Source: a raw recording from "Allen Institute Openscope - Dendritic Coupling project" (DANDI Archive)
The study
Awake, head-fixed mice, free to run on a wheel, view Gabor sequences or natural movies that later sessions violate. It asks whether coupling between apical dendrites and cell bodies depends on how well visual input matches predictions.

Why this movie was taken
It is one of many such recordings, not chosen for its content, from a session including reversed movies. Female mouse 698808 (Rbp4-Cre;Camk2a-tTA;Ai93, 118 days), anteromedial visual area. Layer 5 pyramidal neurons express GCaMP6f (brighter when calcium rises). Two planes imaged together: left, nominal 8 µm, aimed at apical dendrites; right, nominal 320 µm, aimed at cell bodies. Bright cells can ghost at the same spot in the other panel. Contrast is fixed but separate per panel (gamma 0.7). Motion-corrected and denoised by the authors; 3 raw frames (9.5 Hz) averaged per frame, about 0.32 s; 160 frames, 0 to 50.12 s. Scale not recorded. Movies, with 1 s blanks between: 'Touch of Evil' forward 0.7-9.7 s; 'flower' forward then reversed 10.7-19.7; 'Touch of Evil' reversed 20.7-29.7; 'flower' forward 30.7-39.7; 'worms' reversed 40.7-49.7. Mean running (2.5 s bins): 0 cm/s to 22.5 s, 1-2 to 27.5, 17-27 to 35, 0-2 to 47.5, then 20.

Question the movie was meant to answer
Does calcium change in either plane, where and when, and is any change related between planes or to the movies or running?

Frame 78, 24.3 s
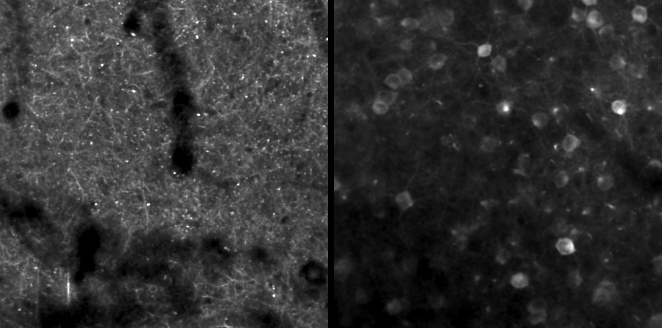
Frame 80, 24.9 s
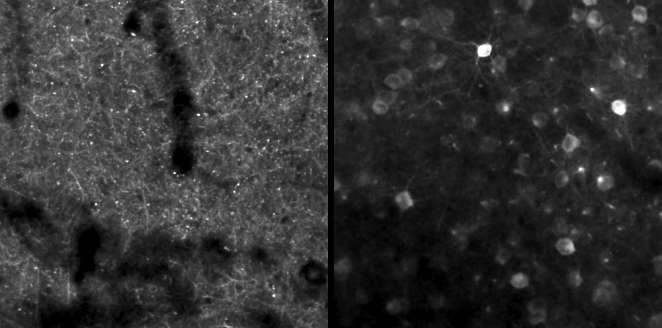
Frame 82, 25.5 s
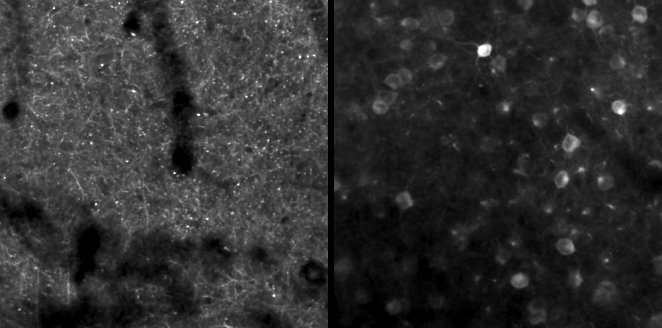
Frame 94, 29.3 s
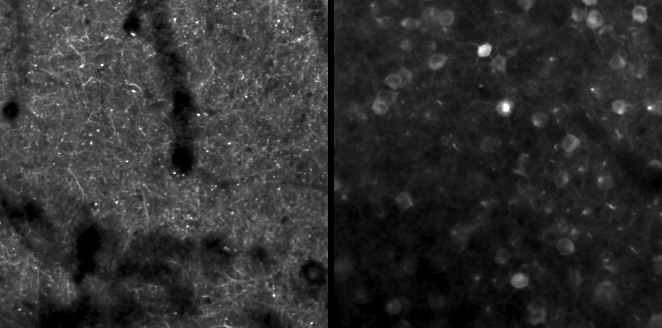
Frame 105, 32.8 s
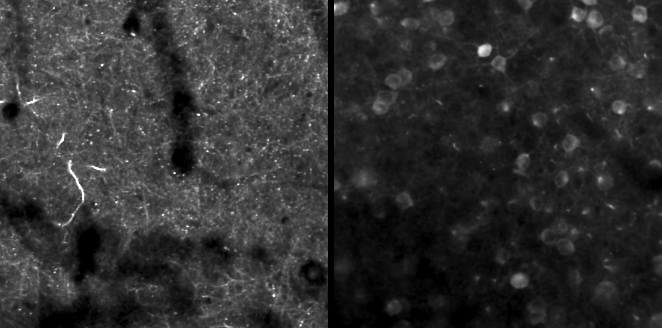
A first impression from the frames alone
The same corner tuft branches fire at nearly the same film content when 'Touch of Evil' is played forward and backward. The frames show some of the same corner branches flashing at 3.2-3.5 s and again, more broadly, at 27.4 s. If the reversed clip is an exact mirror (0.7-9.7 s against 20.7-29.7 s), the content at 3.2-3.5 s returns at 26.9-27.2 s. Visual and sensor delays would push the second response slightly later, which agrees with 27.4 s. The notes called this a recurring arbor but did not test it against mirrored film time. It could be a content-selective tuft response that survives reversal and recruits more branches backward, which bears on prediction. Against it: the arbor at 2.2 s, the diamond soma and the long vessel-side branch do not recur at their mirrored times, running differed, and with this many events one match may be chance.

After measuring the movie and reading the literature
Dendrite flashes match film time, perhaps by chance
One group of dendrite branches in a mouse's visual cortex lit up at nearly the same film moment played forward and backward, but only 1 of 62 groups in this recording did so, which is what chance would give; one other group in the same mouse did it in all three showings of the same film.

What would settle this cannot be run here: all repeats of the film in the session, with eye and pupil records and the film frames. The tests that can be run on this movie come out at chance.

The observation stands. The same top-right corner branches light at 3.15-3.47 s and at 27.4-27.7 s: 251 of 254 pixels recur, against 12 for displaced masks, with drift of at most 0.05 px and no repeated frames. But the arbor fires four times, not two. Of four forward/backward pairings, one fits an exact mirror with 0.18 s delay each way; events at 7.66 and 29.92 s have no partner. Crosstalk may contribute at 7.56 s, not to the matching pair.

Across the plane, 1 of 62 arbors shows a mirrored pair (p 0.45). Fifteen arbors fire in each direction and 4 in both, where independence predicts 3.6. Two forward and two backward events give a match 26% of the time, and without this corner the plane's mirror signal largely vanishes. From this recording, coincidence is the likelier account.

The idea survives because of one other recording of the same mouse, in LM, with no running. There 1 of 34 arbors is active once in each of three 'Touch of Evil' showings, forward at 17.95 s and backward at 33.23 and 43.08 s, at the mirrored moment with delays of 0.22 and 0.29 s. Counting all arbors, the triple match has p 0.012; the two-way count alone is p 0.11. It is silent in the forward half of the mixed clip, where the moment may have returned. Two other animals, in weaker half-film tests, show no dendritic match. So the support is one arbor in one mouse.

The backward event is broader: at matched brightness 479 against 666 px, and 36% of the new pixels are accounted for. This is one event against one, near running onset, and some added patches fire independently. It says nothing yet about prediction.

Averaging of three frames and denoising limit timing to about 0.3 s, and the 50 s excerpt offers one showing per direction, which makes a chance pair easy. Seen: recurring branches and their times. Untested: visual cause, exact mirroring, one neuron per arbor, mechanism.

The nearest opened paper, PMC10619982, shows that mouse visual responses, AM-PM included, can follow frame content when order is scrambled. What remains new is a possible single layer 5 tuft example under reversal.

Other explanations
1) Direction-tolerant response to one film moment: 35-40% for this arbor; evidence above.
2) Film-selective but not moment-selective, a subset of the coincidence account (about 20%): 4 of 4 events fall in or just after 'Touch of Evil', noticed afterwards.
3) Running onset or arousal at 27.4 s (about 10%): speed jumps to 17 cm/s in the bin from 27.5 s. Against: events at 3.15 and 7.56 s at rest, silence at 18-27 cm/s in 30.3-35 s. Pupil unavailable.
4) Crosstalk from the deep plane: unlikely for the pair (deep signal 19 or less at 3.15 and 27.42 s), possible in part at 7.56 s.
5) Different dendrites at one place (about 5%): against, 251 of 254 px and segment traces. An overlapping second arbor remains possible at 7.56 and 29.94 s.
6) Motion, splicing or display artefact (below 3%): drift 0.05 px or less, no duplicate frames.
7) Extra recruitment in reverse because the film violates prediction (about 10%): 64% of the new pixels fail the brightness-matched threshold, so the larger extent is partly real, but it is one event against one, at different running, and some patches fire independently.

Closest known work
Nearest, opened in passages: PMC10619982. In mouse LGN, V1 and AM-PM, a substantial fraction of responses to a scrambled frame sequence, once rearranged and shifted by latency (AM-PM 91 ms), resembles the continuous-film response. Same: frame-content response despite altered order, including AM. Differs: spikes, scrambled not reversed, many repeats, no dendrites. What would be new is only a single layer 5 tuft doing this for reversed playback, with one clear example (second movie).
PMC8397750 (opened, passages): V1 cells give episodes precise in film time with unstable gain. Differs: somata, no reversal retrieved.
PMC6974354 (opened, passages): V1 layer 5 tuft events are mostly tuft-wide, under 3% branch-specific. Differs: no film-moment test.
PMC10860604 (opened by keyword): pattern violations in somata and apical dendrites, Gabors and visual flow. Differs: no reversed films found.
PMC8856714 (opened by keyword): natural and phase-scrambled films. Differs: no dendrites, no reversal retrieved.
PMC12975128 (opened; keyword search for reversed/forward/mirror empty).

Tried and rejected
Population mirroring in this movie: rejected, chance in both planes. Whole-plane correlation peak as independent support: rejected, carried by the corner arbor and a crossing patch. Soma for the corner arbor: none convincing, best correlation 0.60 with a weak spot. Same-order alignment: no zero-lag peak. My first draft called extra recruitment mostly a brightness effect; the matched threshold shows only 36% of new pixels are explained so.
Positive controls are mixed: forward flower repeated in 15984274 peaks at zero lag in both planes (0.043, 0.207), and two reversed showings in 15985773 do too; repeated worms in 15984274, and the flower first halves here and in 15984290, do not. A null is therefore weak.
Second movie, deep plane: one triple-matched cell of 52, p 0.036, but two-way mirror count p 0.34, so not claimed. Other-animal tests: no dendritic match; a deep-plane 0.21 at lag 4 in 15985024 lies outside the expected lag.
Processing: the authors' denoising and 3-frame averaging may spread or sharpen events and limit timing to about 0.3 s, widening the match window; the 50 s excerpt leaves one forward and one reversed showing here, so it can produce a chance pair. Single-plane imaging hides parts of arbors. The gamma was undone before measurement. None of these creates the branch shapes.

